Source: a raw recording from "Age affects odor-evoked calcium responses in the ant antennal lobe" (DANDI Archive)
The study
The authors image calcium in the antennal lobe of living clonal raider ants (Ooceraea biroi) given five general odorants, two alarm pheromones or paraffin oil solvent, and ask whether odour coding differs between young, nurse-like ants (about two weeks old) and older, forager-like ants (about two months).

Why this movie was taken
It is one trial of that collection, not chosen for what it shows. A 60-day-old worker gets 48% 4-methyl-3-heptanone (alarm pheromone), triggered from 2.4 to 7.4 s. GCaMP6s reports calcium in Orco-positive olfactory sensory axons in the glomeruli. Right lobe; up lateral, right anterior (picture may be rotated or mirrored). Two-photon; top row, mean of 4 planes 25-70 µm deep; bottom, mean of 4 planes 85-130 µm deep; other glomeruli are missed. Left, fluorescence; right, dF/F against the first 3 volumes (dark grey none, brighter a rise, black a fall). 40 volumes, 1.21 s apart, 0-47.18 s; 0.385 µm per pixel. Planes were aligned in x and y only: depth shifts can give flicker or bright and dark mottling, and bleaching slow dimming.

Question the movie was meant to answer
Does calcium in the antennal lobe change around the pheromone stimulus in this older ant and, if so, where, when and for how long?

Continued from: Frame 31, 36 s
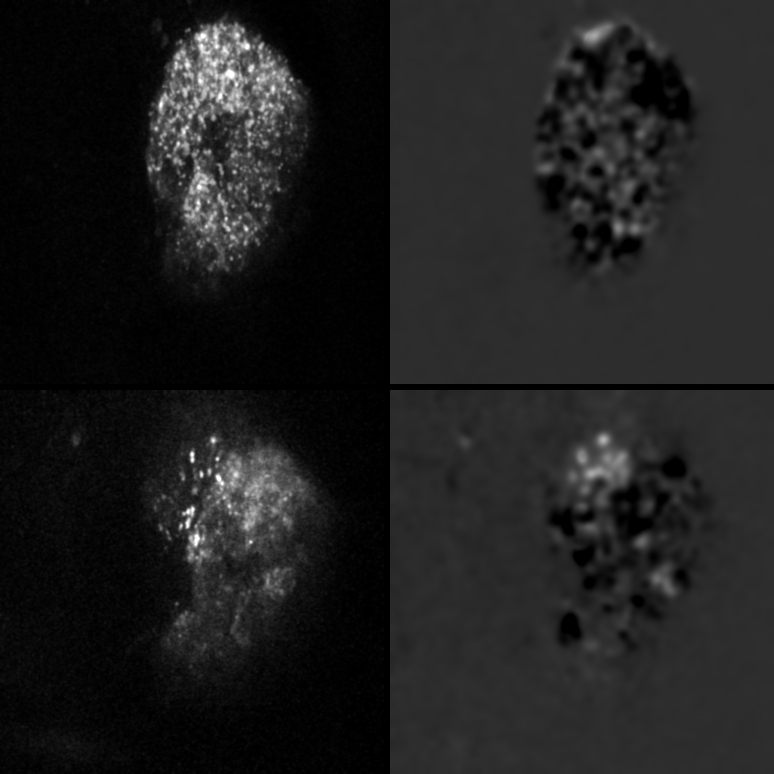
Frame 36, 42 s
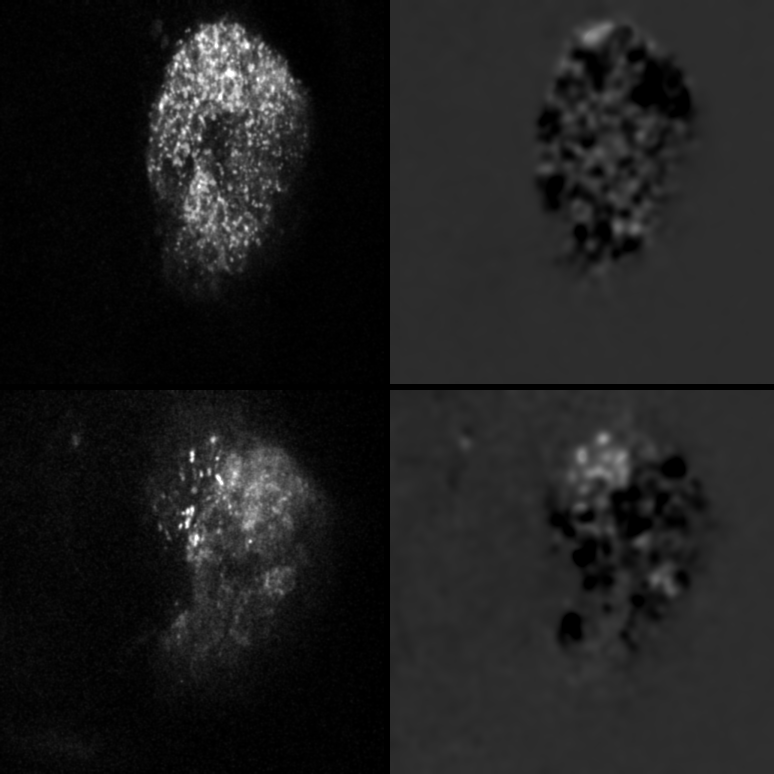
The receptor axons show no new odour response. The bright part of the candidate anterior glomerulus stays modestly above baseline almost 35 s after valve closure, but it is still sinking: it dims from 36 s to a low at 40 s and only partly recovers by 42 s, beside the same dark anterolateral neighbour. GCaMP6s would have decayed long before this if calcium entry had stopped. So either a little pheromone still lingers at the receptors or, more likely for this late remnant, the planes cut the glomerulus at a different level than during baseline. Much of the dip at 40 s is movement, because the lateral rise weakens in the same volume; slow bleaching probably adds to the decline. The early rise within the odour pulse remains the better evidence for sensory input.

The lateral axons brighten at 38 s, weaken to a low at 40 s and partly recover by 42 s, with their puncta in a fixed arrangement, so the lobe is probably still bobbing slightly around its new position. The central and posterior losses in the deeper lobe broaden a little as the lateral rise weakens and do not fully recover with it. Slow drift or bleaching explains that better than fresh inhibition.

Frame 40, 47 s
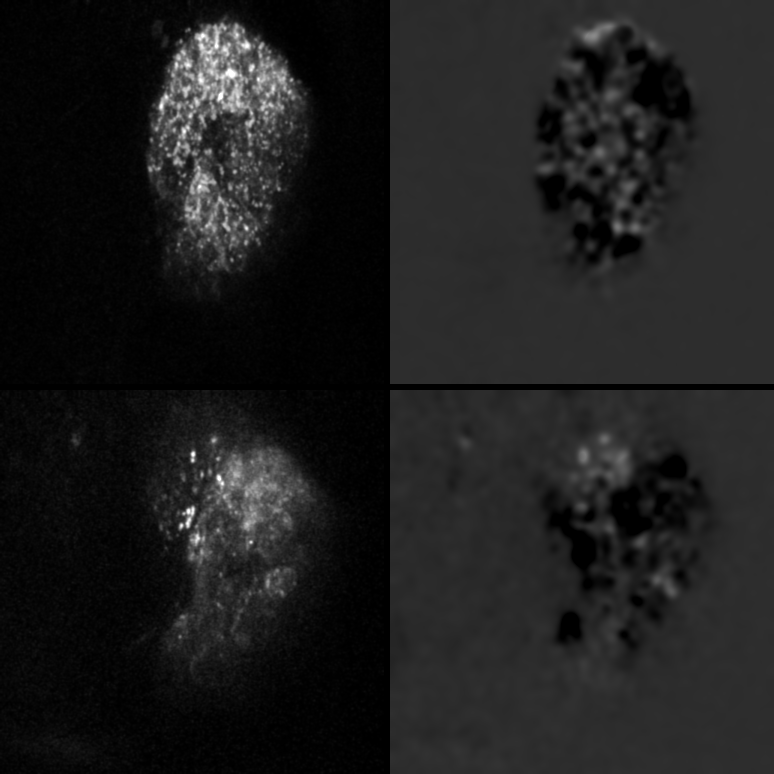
The receptor axons end the recording without a new odour response and without the lobe returning to its starting position. The bright part of the candidate anterior glomerulus continues its slow decline without a distinct step at 47 s; almost 40 s after valve closure it carries about half of the rise it still had at 30 s. The lateral rise weakens in the last volume, and the posterior losses merge further, so the lobe is still shifting slightly. The ring of terminals around the glomerulus, visible from the start, is unevenly bright, its posterior edge up and its anterolateral side down, as if the planes now cut it at a different level. What is left of the rise there may therefore not be calcium.

Overall, the best evidence for pheromone input is this one compact site in the deeper lobe, which rose within the odour pulse and stayed raised through two tissue swings. Judged at comparable tissue positions, the glomerulus as a whole was most clearly raised from about 6 to 18 s, waned by 25 s and had no clear excess from about 27-30 s onward. The widespread losses do not establish inhibition. Repeat trials with solvent controls would be needed to confirm the response.

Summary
Orco-positive receptor neurons carry odour information from the antenna into glomeruli of the antennal lobe. Their spikes let calcium into the axon terminals, triggering transmitter release; GCaMP6s therefore reports sensory input here. At 0 s no glomerulus stood out. From 2 s the lobe repeatedly shifted, probably in depth, making lateral spots flip together with mottling and losses elsewhere. Against this, one glomerulus about 13 µm across on the anterior side of the deeper lobe rose during the odour pulse. It brightened briefly with the movement at 4 s, was weak at 5 s and clear by 7 s. Its rise survived opposite tissue positions at 8, 10 and 12 s and was still strong at 17 s, joined by a smaller anteromedial spot. Beginning in the same pulse, a compact anterolateral area of the shallower lobe lost about a quarter of its fluorescence by 24 s; a posteromedial loss also deepened. By 25 s the candidate glomerulus was waning. From 27 to 30 s the lobe drifted further, and after that the glomerulus as a whole was no brighter than its position predicted, although part of it stayed weakly above baseline to 47 s.

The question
Partly. Calcium probably rises in one glomerulus, or two adjoining ones, on the anterior side of the deeper lobe. Its appearance at 5–7 s, during the pulse, and persistence through the swings at 8–12 s are the best evidence. At comparable tissue positions the whole glomerulus is raised by roughly a fifth to a quarter from 8 to 18 s, less at 25 s, and shows no clear excess from 27–30 s. This timing rests on using the lateral spots as a guide to depth, so it is approximate. The same ant's propionic acid trial is a useful comparison. There, weaker versions of the two bright spots and their dark neighbour appear at the same place, so displacement shapes the pattern, but the glomerulus shows no comparable excess. That trial drives another glomerulus far more strongly, so this pheromone response is weak and its confidence only moderate. The shallower lobe shows no convincing focal rise. One trial without a solvent comparison cannot prove that the pheromone caused the change, or show an effect of age.

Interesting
1. The candidate glomerulus outlasts the pulse by more than 10 s. GCaMP6s halves within about 0.4–1.8 s in mouse cortical neurons (PMC4177405), so lingering pheromone or sustained receptor firing probably keeps alarm input active. Long responses are real in this preparation: the strong response to propionic acid in this ant lasts to the end of its trial. I am moderately confident of persistence to about 18 s, less so to 25 s, and not beyond 30 s. Antennal recordings with measured odour clearance, plus a calcium-insensitive reference fluorophore, would test this.

2. The anterolateral loss in the shallower lobe starts at about 6 s, deepens almost steadily through the swings and never recovers. Those axons could be losing activity through receptor inhibition or presynaptic inhibition, which GABA produces at such terminals in flies (PMC4994068). However, the same area also dims at first after propionic acid, then brightens late, so slow displacement or an odour-independent decline is at least as likely. The posteromedial loss also occurs with propionic acid and is not specific to the pheromone. Solvent trials, faster volumetric imaging and GABA-receptor blockers would help separate these.

3. The smaller anteromedial spot accompanies the main patch at 10 and 17 s. Both lie on the ring of terminals that outlines one glomerulus, which favours two parts of the same one, but a second, co-activated glomerulus is possible. Imaging single planes at finer depth spacing, then matching them to glomerular boundaries in a stained lobe, would decide.

